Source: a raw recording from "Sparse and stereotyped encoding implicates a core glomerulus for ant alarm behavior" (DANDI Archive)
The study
The authors image odour-evoked calcium signals in the antennal lobe, the brain's first smell centre, of living clonal raider ants (Ooceraea biroi), using alarm pheromones, general odorants and a paraffin oil control. They ask how alarm pheromones are represented across glomeruli and how alike this is between individuals.

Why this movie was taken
It is one of many recordings, one odour each, made to compare odours and ants; it was not chosen for what it shows. A worker 97-104 days into adulthood expresses GCaMP6s in olfactory sensory neurons, whose axons end in the glomeruli; brighter means higher calcium. The alarm pheromone 4-methyl-3-heptanone (3%) is given from 2.3 to 7.3 s. Right antennal lobe; lateral up, anterior right, though the picture may be rotated or mirrored. Two-photon, 40 volumes about 1.2 s apart, 0-47.18 s; 0.385 µm per pixel. Left: fluorescence, maximum projection of 8 planes (35-140 µm deep), dim planes brightened. Right: largest dF/F among these planes, black 0% or less, white +209%; falls are not shown. The baseline is only the first two volumes. Sideways shifts were corrected, but movement or depth drift can still give speckle, patches or bright edges. Depth is lost in projection.

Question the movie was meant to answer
Does fluorescence in the antennal lobe change around the odour, and if so where, when and for how long?

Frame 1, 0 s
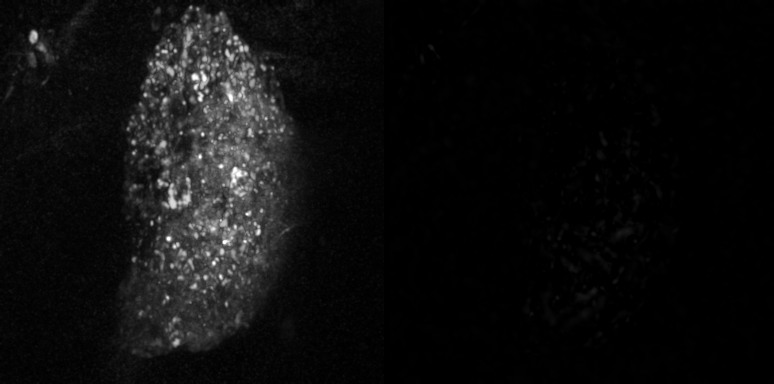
The antennal lobe gathers the axons of olfactory sensory neurons, whose cell bodies sit in the antenna. In insects generally, neurons with the same odorant receptor converge on one glomerulus, where they contact projection neurons and local interneurons. Clonal raider ants have about 500 glomeruli, so an odour can be encoded by which few of them become active. Here GCaMP6s sits only in the sensory neurons: an odour that opens their receptor channels should drive spikes into the axon terminals, open voltage-gated calcium channels and brighten particular glomeruli. The signal therefore reports input to the lobe, not its output. The experiment asks which inputs an alarm pheromone recruits.

No odour has arrived yet, and the sensory terminals are at rest. Their resting GCaMP fluorescence fills the elongated lobe as a diffuse haze, with individual glomeruli hard to separate because depths are overlaid. The many bright granules are probably indicator-rich swellings, aggregates or autofluorescent deposits in this older worker; brightness alone does not make them active. The dF/F map is nearly empty, with faint speckle that fits noise or slight movement. Since this volume helps define the baseline, that quiet is partly built in and cannot exclude steady spontaneous firing.

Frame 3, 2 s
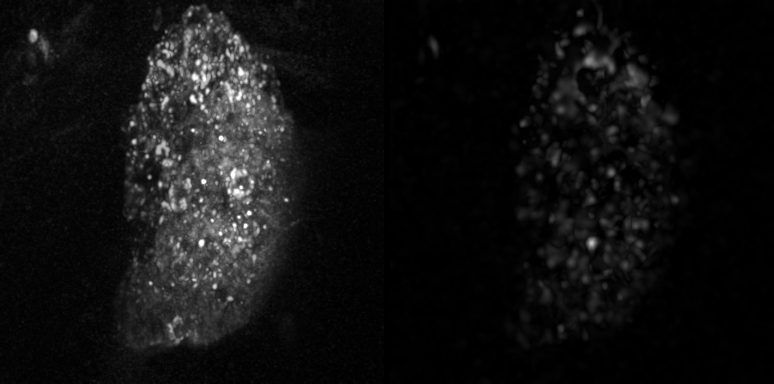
The lobe moves in depth just as the odour is due to arrive, so most of this volume's change cannot be read as olfactory input. The movement began before the odour, because the granules already differ somewhat between the two baseline volumes. Now a different set of granules appears across much of the lobe, and the cluster near its medial end changes shape, as expected if other terminals entered the sampled planes. Patchy dF/F gains then appear nearly everywhere at once, even in a structure outside the lobe. Ants' brains often move with muscle contraction or haemolymph pumping.

The volume falls at about 2.4 s, barely after the nominal onset, which leaves little time for odour to reach the antenna. The strongest gain is a compact spot in the medial half of the lobe. It was already faintly visible at 1 s, before the odour, so it is probably a granule entering the planes. Broader, smoother patches around a dark gap near the lateral end are closer to glomerular size, but they may equally be displaced tissue. True input should persist or grow in the same place while the odour lasts.

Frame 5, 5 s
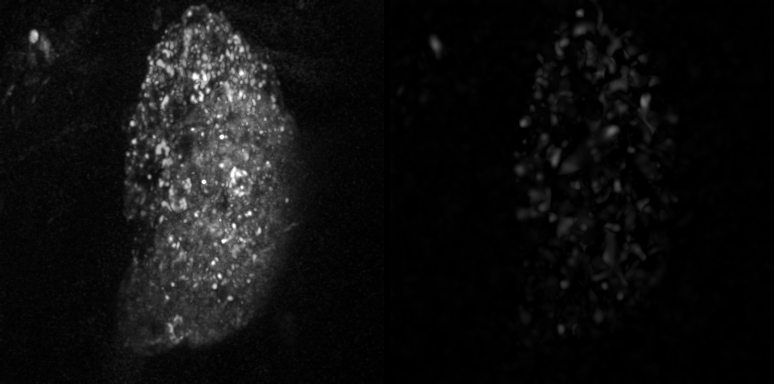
The sensory terminals still show no convincing response to the pheromone, although the odour has now been on for about 2.5 s. The broad patches at the lateral end, the best candidates so far, held for one more volume and then nearly vanished by 4.8 s. Terminals whose receptors are still being driven should keep their calcium raised, and GCaMP6s usually decays slowly enough to blur so abrupt a loss. Resting granules also rearranged in the same step, and dF/F was redrawn across the lobe as small angular fragments, so a second tissue shift is the likelier cause. Adaptation or GABA-mediated presynaptic inhibition could lower terminal calcium, but neither would rearrange granules.

A smooth patch and a fainter oblique one have appeared in the middle of the lobe, and a few patches along one edge have lasted since 2 s. These could contain real glomerular input, but the structure outside the lobe, not expected to carry it, stays raised too. Whether the central pair persists is the next test.

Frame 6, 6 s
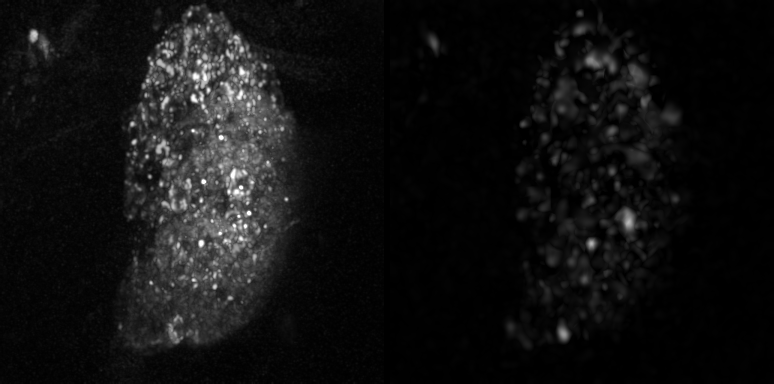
The sensory axons of one glomerulus now begin to fill with calcium, 3.7 s into the odour. In the anterior medial half of the lobe, a compact patch rises in one volume, and its centre reaches about 100% dF/F. The brain has swung back to its 2-4 s depth, where granules looked almost the same but this place stayed near 20%. Displacement alone therefore explains the rise poorly. In another recording of this ant with the same ketone, the same territory also first brightens at 5-6 s. The delay after nominal onset could include travel of the odour to the antenna.

A second compact gain appears in the bright cluster at the lobe's medial end, also absent at 2-4 s. It may be another input, but it lies on bright granules and is less certain.

The other gains look like displacement. The smooth patch and its oblique neighbour seen in mid-lobe at 5 s are gone. The broad gains around the dark gap return together with the 2-4 s granule pattern, as does the compact medial spot first seen before the odour. The structure outside the lobe remains raised.

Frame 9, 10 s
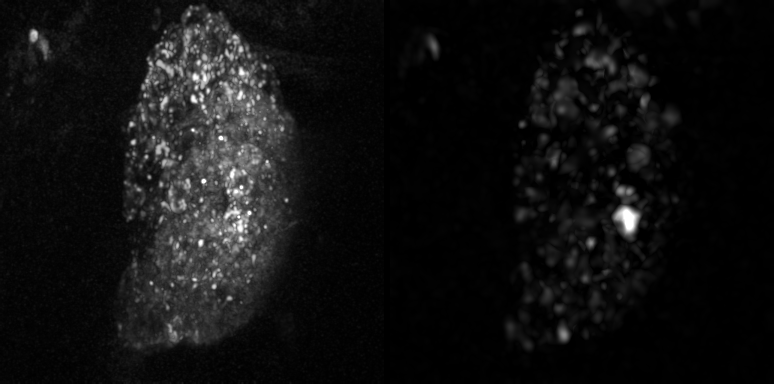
Calcium climbs steadily in the sensory terminals of the main glomerulus, in the anterior medial half of the lobe. Averaged over its territory, dF/F rises from about 40% at 6 s to 80% at 7 s and 105% at 8-10 s, while granules hold position. Spikes arriving at the axon terminals, opening voltage-gated calcium channels, would produce this growth in place. The rise began before the nominal offset at 7.3 s and outlasts it. Odour lingering at the antenna, slow receptor shut-off and GCaMP6s's slow decay could each contribute.

The input broadens slightly. Farther lateral, an oblique smear strengthens into a faint round patch, with depth unchanged. A small pair of spots just lateral to the main glomerulus brightens mainly by 9.7 s, perhaps a neighbouring glomerulus or part of the same one. The compact gain at the lobe's medial end peaks at 7 s and then weakens, as a briefer input might.

Gains around the dark gap and outside the lobe barely change, so they probably still reflect the earlier shift.

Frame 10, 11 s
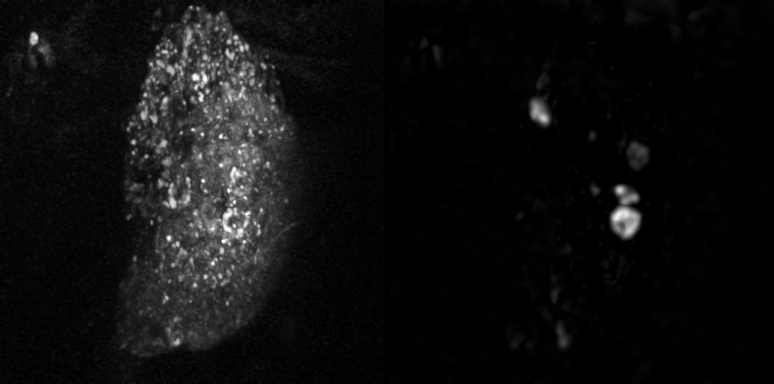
The pheromone's input now stands out as sparse and glomerular: sensory terminals in about four compact territories hold raised calcium while most of the lobe is near baseline. The brain has swung back to its baseline depth, because granules rearrange to match the first two volumes and the scattered gains, including those around the dark gap, almost vanish. That supports reading them as displacement.

The main glomerulus survives this return as a rounded territory about 13 µm across with a dimmer interior. Averaged over its outline it is as strong as at 10 s, near 110% dF/F, although its brightest point is lower in this section. Its lobed neighbour is clear, and the faint round patch farther lateral becomes a polygon. The cluster at the lobe's medial end keeps a weaker gain.

A strong patch in the posterior lateral half appears newly. It was absent at 5 s, at a fairly similar depth, so its terminals probably responded in between, hidden while the brain was elsewhere. Another recording of this ant with the same ketone shows this patch rising at 5-6 s together with the main glomerulus. Calcium thus remains high about 3.6 s after nominal offset.

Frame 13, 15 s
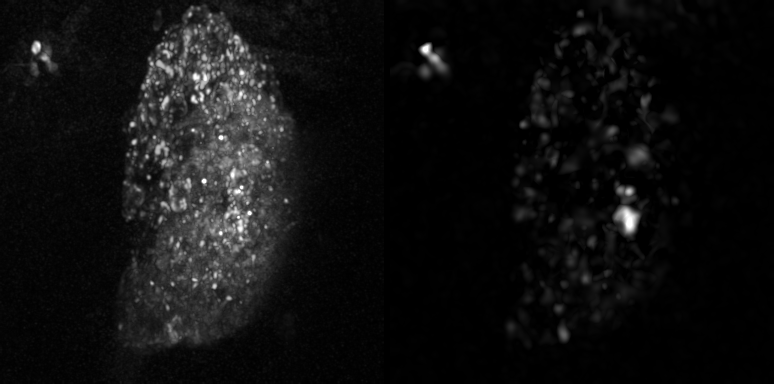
Sensory terminals in the main anterior glomerulus begin a slow decline, about 7 s after nominal odour offset. Averaged over its territory, dF/F slips from about 110% at 11 s to about 85% at 15 s, although its brightest part stays near the top of the scale. Falling spike input, with pumps and exchangers clearing calcium, would produce this, slowed perhaps by residual pheromone or receptors that shut off slowly.

The posterior lateral patch dims much more and is barely distinguishable by 14.5 s, but this is not good evidence of faster clearance. The brain is drifting in depth again: granules return toward their 2-10 s pattern, a position in which this patch was hardly visible, and weak fragments accumulate across the lobe. Its terminals are probably leaving the sampled planes.

The polygon farther lateral softens but remains. In the neighbouring pair, one spot brightens while its partner dims, so the pair does not follow the main glomerulus. The structure outside the lobe flares, mostly in the last step. The main glomerulus's change from a rounded outline to an irregular wedge also fits a different section through it.

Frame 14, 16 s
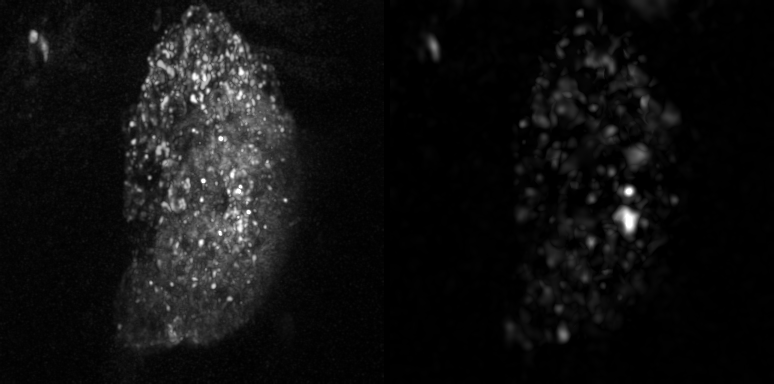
The main anterior glomerulus keeps its raised terminal calcium more than 8 s after nominal odour offset. It holds its position and irregular wedge shape, still near the top of the dF/F scale, and the softened polygon farther lateral also persists. Such slow decay could reflect continued spiking from lingering pheromone or slow calcium clearance, but one volume cannot separate these.

Its small neighbour changes differently: one member of the pair becomes a compact, round, very bright spot while the other dims. This spot has been brightening for several volumes, and it was far weaker at 8-10 s, when the granules lay at much the same depth. Brain movement alone therefore explains it poorly. A local calcium rise in a few terminals, or a granule that moved within the tissue, could produce it; a small confined point is not evidence that a whole glomerulus was recruited again.

The brain is probably still drifting in depth. Broad, weak gains spread through the lateral half and speckle increases elsewhere, while the structure outside the lobe dims and changes shape. No new glomerulus can be read as active.

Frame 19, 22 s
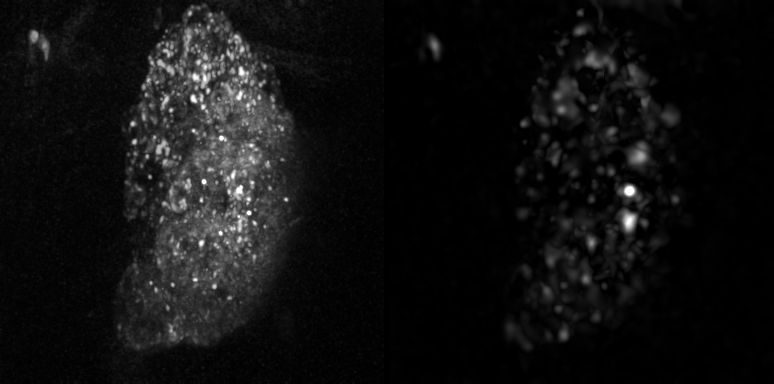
The main anterior glomerulus is slowly losing its raised terminal calcium, about 14.5 s after nominal odour offset. Its wedge alternates between broader and narrower outlines as the brain rocks in depth, but averaged over the territory dF/F falls steadily, from about 70% at 17 s to 55% at 22 s, when the surrounding pattern of gains looked much the same. That makes a real decline more likely than displacement alone. Falling spike input, with pumps and exchangers clearing calcium, would produce it. The slow pace suggests that residual pheromone or lasting receptor activity still drives some firing, because GCaMP6s decay alone is usually faster.

The round neighbouring spot stays at the top of the scale throughout, so it does not share this time course and its source remains open. The polygon farther lateral fluctuates without a clear loss; persistent input or a depth offset could each sustain it. The posterior lateral patch partly returns at 21 s, just as broad gains at the lateral end fade, and weakens at 22 s as they come back. Both changes point to movement rather than new olfactory input.

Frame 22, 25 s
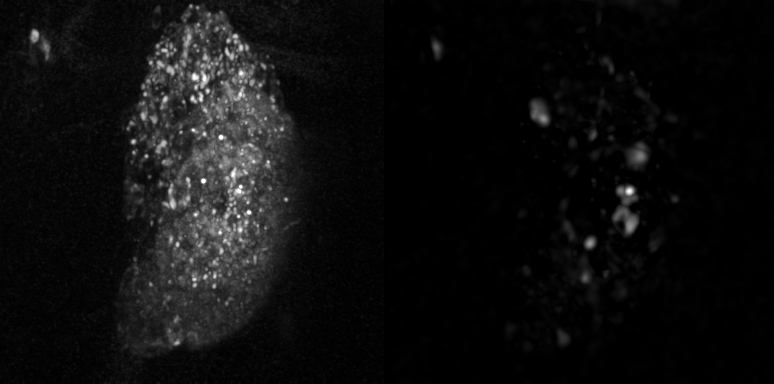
Terminals in the main anterior glomerulus have lost more than half of their calcium signal about 18 s after nominal odour offset, yet remain clearly raised. By 25 s the brain has swung back toward its baseline depth: granules rearrange and the scattered gains collapse, while the main glomerulus, its lobed neighbour and the polygon farther lateral remain. The granules match those at 12-13 s well, which allows a fair comparison: the main glomerulus averaged about 100% dF/F then and about 40% now. It is rounded again with a dim centre, and its neighbour shows its lobes together with the bright spot.

The posterior lateral patch reappears at close to its 12-13 s strength. Its terminals were probably outside the sampled planes in between, and they seem to lose calcium more slowly than those of the main glomerulus, though renewed firing is possible.

Lingering pheromone or slow receptor shut-off could sustain this input. Slight depth mismatch could also contribute, and the structure outside the lobe stays faintly raised. The compact spot medial to the main glomerulus returns where it lay at 1-10 s. It was already there before the odour, so it is probably a granule.

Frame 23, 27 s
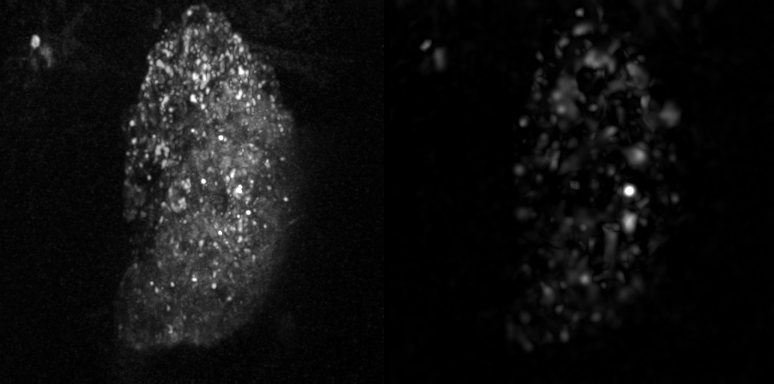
The same few sensory inputs probably remain active about 19 s after nominal odour offset, but the brain has moved off its baseline depth again, so this volume shows little about their decay. Granules rearrange, weak gains return across the lobe and around the dark gap, and the structure outside the lobe changes shape. The main anterior glomerulus shrinks from its rounded, dim-centred form to a compact wedge yet stays fairly bright, and the polygon farther lateral holds its place. These two are the inputs visible in both depth states.

The posterior lateral patch vanishes within one volume, too abruptly for ordinary calcium clearance, so its terminals probably leave the sampled planes. The main glomerulus's neighbour again becomes one round, very bright spot as its other lobe dims, so this depth favours the spot. The spot medial to the main glomerulus fades sharply in the same step, which suits a granule leaving the planes and gives no evidence of sustained input. Decay is best compared only between volumes at matching depth.

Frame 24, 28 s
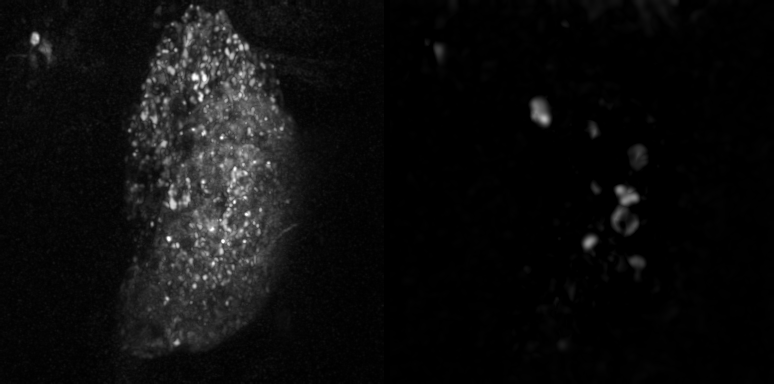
Sensory terminals in the main anterior glomerulus have lost about three quarters of their calcium signal, yet the sparse set of active glomeruli can still be recognised about 20 s after nominal odour offset. The brain has swung back to its baseline depth: granules rearrange to match 11 s, the scattered gains collapse, and the main glomerulus, its lobed neighbour, the polygon farther lateral and the posterior lateral patch all stand out together. Against 11 s, at closely similar depth, the main glomerulus falls from about 110% to 25% dF/F, while its neighbour and the posterior lateral patch lose less than a fifth. Either these inputs really decay at different rates, or a slight depth mismatch props up the slower ones.

The main glomerulus is now a clear, moderately bright ring. In some insects, including honeybees, sensory axons of many glomeruli end mainly in the outer rind, so the ring could reflect that anatomy; an unresponsive core is another possibility.

The spot medial to the main glomerulus is back too. It was seen before the odour and comes and goes with depth, so a granule remains the best reading.

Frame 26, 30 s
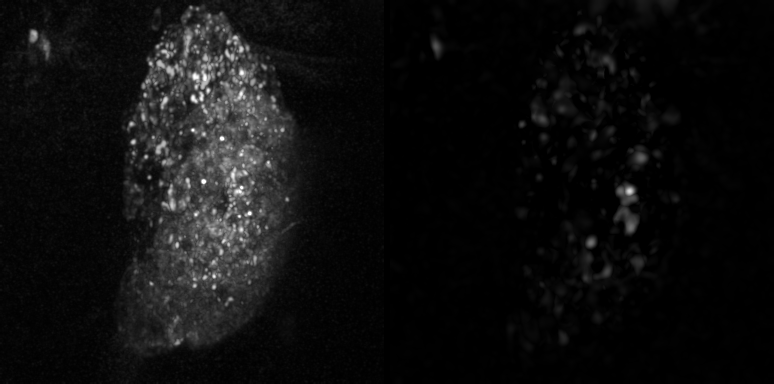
Sensory terminals in the same few glomeruli still hold some raised calcium about 23 s after nominal odour offset. From 28 to 29 s granules stay close to the same positions: the ring-shaped main anterior glomerulus and its lobed neighbour barely change, while the polygon farther lateral dims a little. One volume is too short to show the slow decline of the main glomerulus, which now averages only 20-25% dF/F. The posterior lateral patch drops by about a third in the same step, from calcium clearance or a small depth change.

By 30 s the brain has moved again: granules rearrange and weak gains scatter across the lobe. This position seems intermediate, because the neighbour shows its lobes and the very bright round spot together; the spot coincides with one member of the earlier pair. The main glomerulus becomes a notched wedge, so its ring and wedge are probably different sections through one glomerulus. The posterior lateral patch collapses to a faint remnant, too fast for clearance alone. The spot medial to the main glomerulus shrinks but stays, as a granule near the edge of the planes would.

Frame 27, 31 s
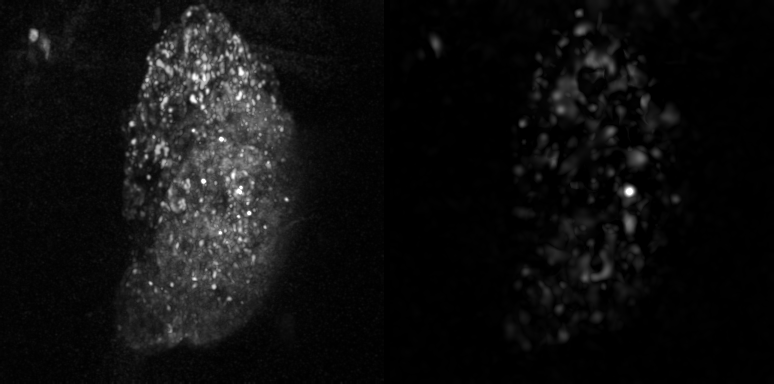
Sensory terminals in the main anterior glomerulus still show slightly raised calcium about 24 s after nominal odour offset, about 20% dF/F on average, but the brain has moved further from its baseline depth, so this volume says little about how fast that calcium is clearing. Granules rearrange, and weak gains spread through the lobe and return around the dark gap. The main glomerulus narrows from a notched wedge to a small, moderately bright oblong, probably a section nearer its edge. The polygon farther lateral holds its place through this shift.

The neighbour's lobes largely vanish while the round spot in the same place returns to the top of the scale. Here a compact bright object coming further into the planes explains the step better than a burst of input confined to one point. The spot medial to the main glomerulus disappears with the same shift, and a curved, weak gain strengthens nearby, medial to it; it came with the movement, so it is probably displaced tissue.

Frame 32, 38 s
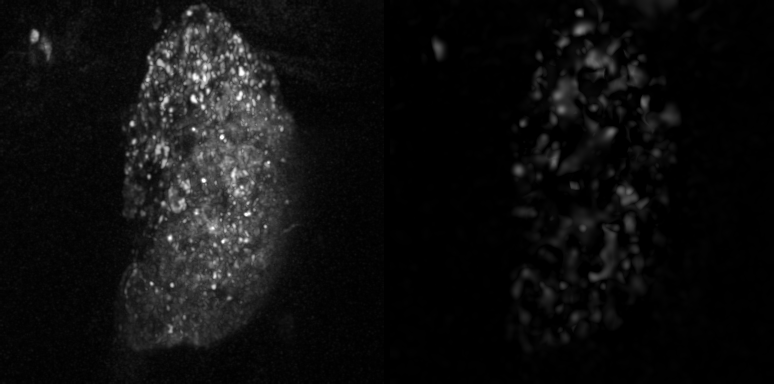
The main anterior glomerulus is probably losing terminal calcium slowly while the brain sits at a nearly steady depth. From 31 to 36 s granules mostly hold position and the round spot stays at the top of the scale, yet the glomerulus's oblong section shrinks by about a third and dims slightly. Falling spike input and calcium clearance would do this. However, broad, weak gains build up medially over the same volumes, so slow drift toward its edge is an alternative. The polygon farther lateral does not clearly decline before 36 s, when it forms the rounded end of an arched gain.

At 38 s, about 30 s after nominal offset, the tissue jumps to another depth. Granules rearrange, the round spot gives way to a dim, lobed cluster, and an oblique gain appears farther lateral. The polygon also vanishes in this one step, too fast for clearance, so its visibility too depends on depth. The main glomerulus remains as a faint oblong. The curved gain medial to it persists, but because it arrived with movement it remains weak evidence of input.

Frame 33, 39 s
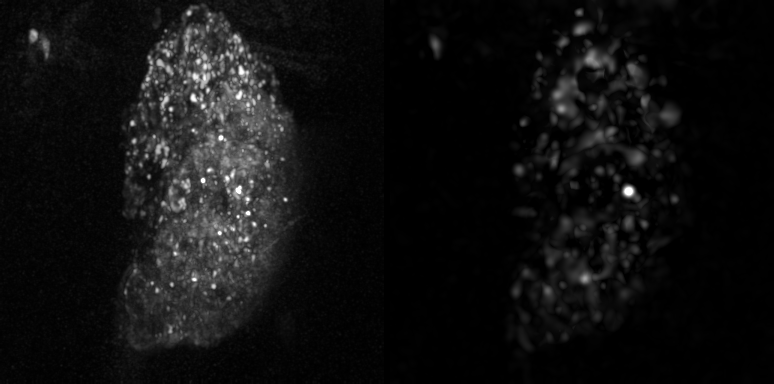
The brain shifts depth again, so this volume gives no secure evidence of renewed pheromone input about 32 s after nominal offset. The round spot beside the main anterior glomerulus returns from a dim, lobed cluster to the top of the scale in one volume. It coincides with a compact bright granule in the fluorescence, while the surrounding tissue barely brightens. Terminals firing together should raise calcium across a glomerulus, so in this step a granule re-entering the sampled planes is the better explanation.

The main glomerulus persists only as a faint, compact patch, consistent with low remaining calcium or a section near its edge. Farther lateral, the oblique gain is replaced by the arched one seen at 36 s, and its rounded end lies where the polygon was. The brain has thus returned close to its 36 s depth, and part of the polygon may be back in the planes rather than newly active. The curved medial gain thins and breaks up, further weakening it as a candidate input.

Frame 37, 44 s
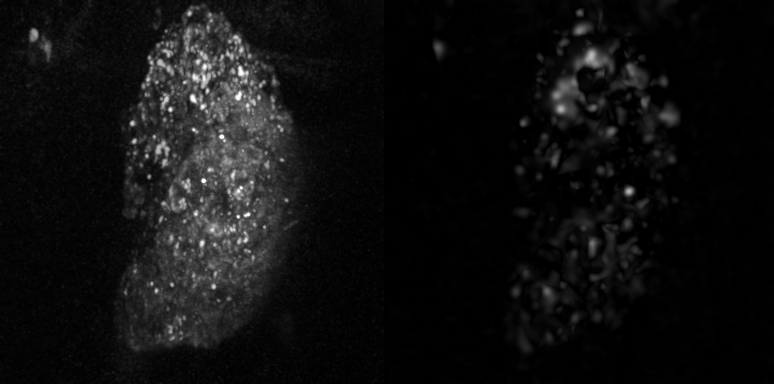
The sensory terminals show no new pheromone input, and the main anterior glomerulus stays at a low level about 36 s after nominal odour offset. From 39 to 41 s its small faint patch averages 15-20% dF/F without brightening or clearly fading, and it is weaker by 42-44 s. Its calcium may be settling near rest, or this section may catch only its edge. The brain keeps drifting slightly: granules rearrange a little in every volume, with no single large jump.

The arched gain and its rounded end weaken unevenly from 40 s and have almost vanished by 44 s. The round spot beside the main glomerulus dims at 44 s, dropping well below the top of the scale. Granules change no more in this step than in the ones before, so a small depth change is possible but not clearly seen. The rounded end lies where the polygon was; it could be that input fading or tissue slipping out of the planes. Gains around the dark gap keep rising slowly, which points to drift. Without a return to baseline depth, full recovery cannot be judged.

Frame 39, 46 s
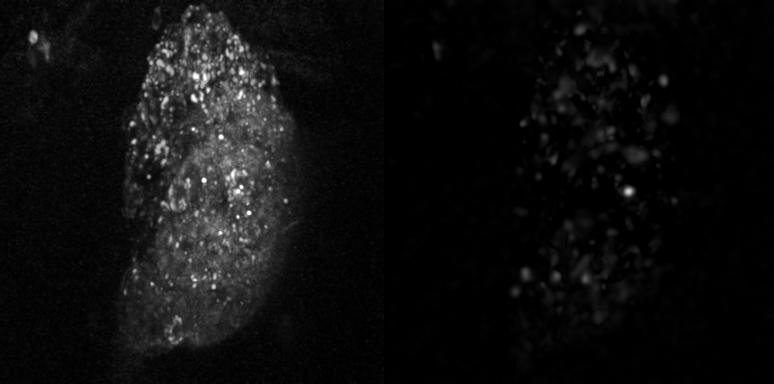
The main anterior glomerulus has probably returned near rest about 39 s after nominal odour offset. At 46 s the brain swings part of the way back toward baseline depth: granules rearrange to resemble those at 13-19 s and 30 s, and gains around the dark gap collapse. In those earlier volumes this glomerulus was clearly raised; now its territory averages only a few percent dF/F and cannot be told apart from its surroundings. The posterior lateral patch is also only faint. The depth match is imperfect, so recovery is likely rather than proven, and slow bleaching may lower the value slightly.

From 44 to 45 s granules mostly hold position, yet the round spot beside this glomerulus climbs back to the top of the scale, with only slight gains nearby. A local calcium rise in a few terminals is possible, as is a small depth change that mainly affects one compact bright object.

The arch with its rounded end, missing at 44-45 s, returns faintly with the shift, which supports displaced tissue.

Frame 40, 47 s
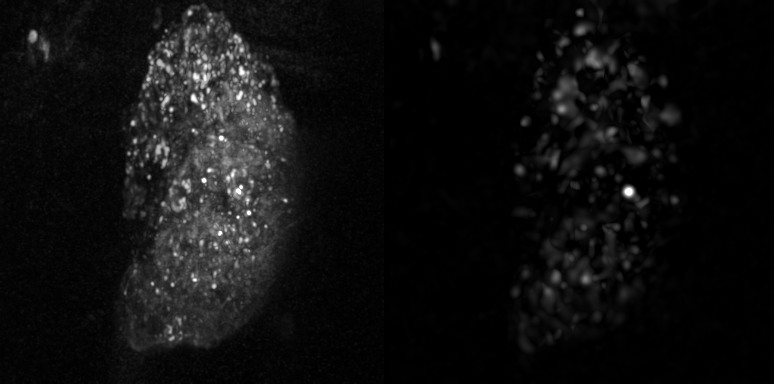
The sensory terminals show no new glomerular input in this last volume, about 40 s after nominal odour offset. The brain has shifted depth again: granules rearrange, the cluster at the lobe's medial end breaks up, and weak gains strengthen together across the lobe and around the dark gap. The round spot returns to the top of the scale, this time with a tissue shift, although its rise at 45 s at steady depth stays unexplained. A faint oblong appears beside it, no stronger than fragments elsewhere, so no response can be recognised in the main anterior glomerulus.

Overall, the recording supports sparse pheromone input to roughly four territories, clearest at 11, 25 and 28-29 s, when the brain was near baseline depth. The main glomerulus began to rise between 5 and 6 s, during the odour, peaked at 8-11 s and lost about three quarters of its signal by 28 s. Another recording of this ant with the same ketone repeats this glomerulus and the posterior lateral patch. Without a paraffin oil trial, the recording cannot show that the response is specific to this pheromone.

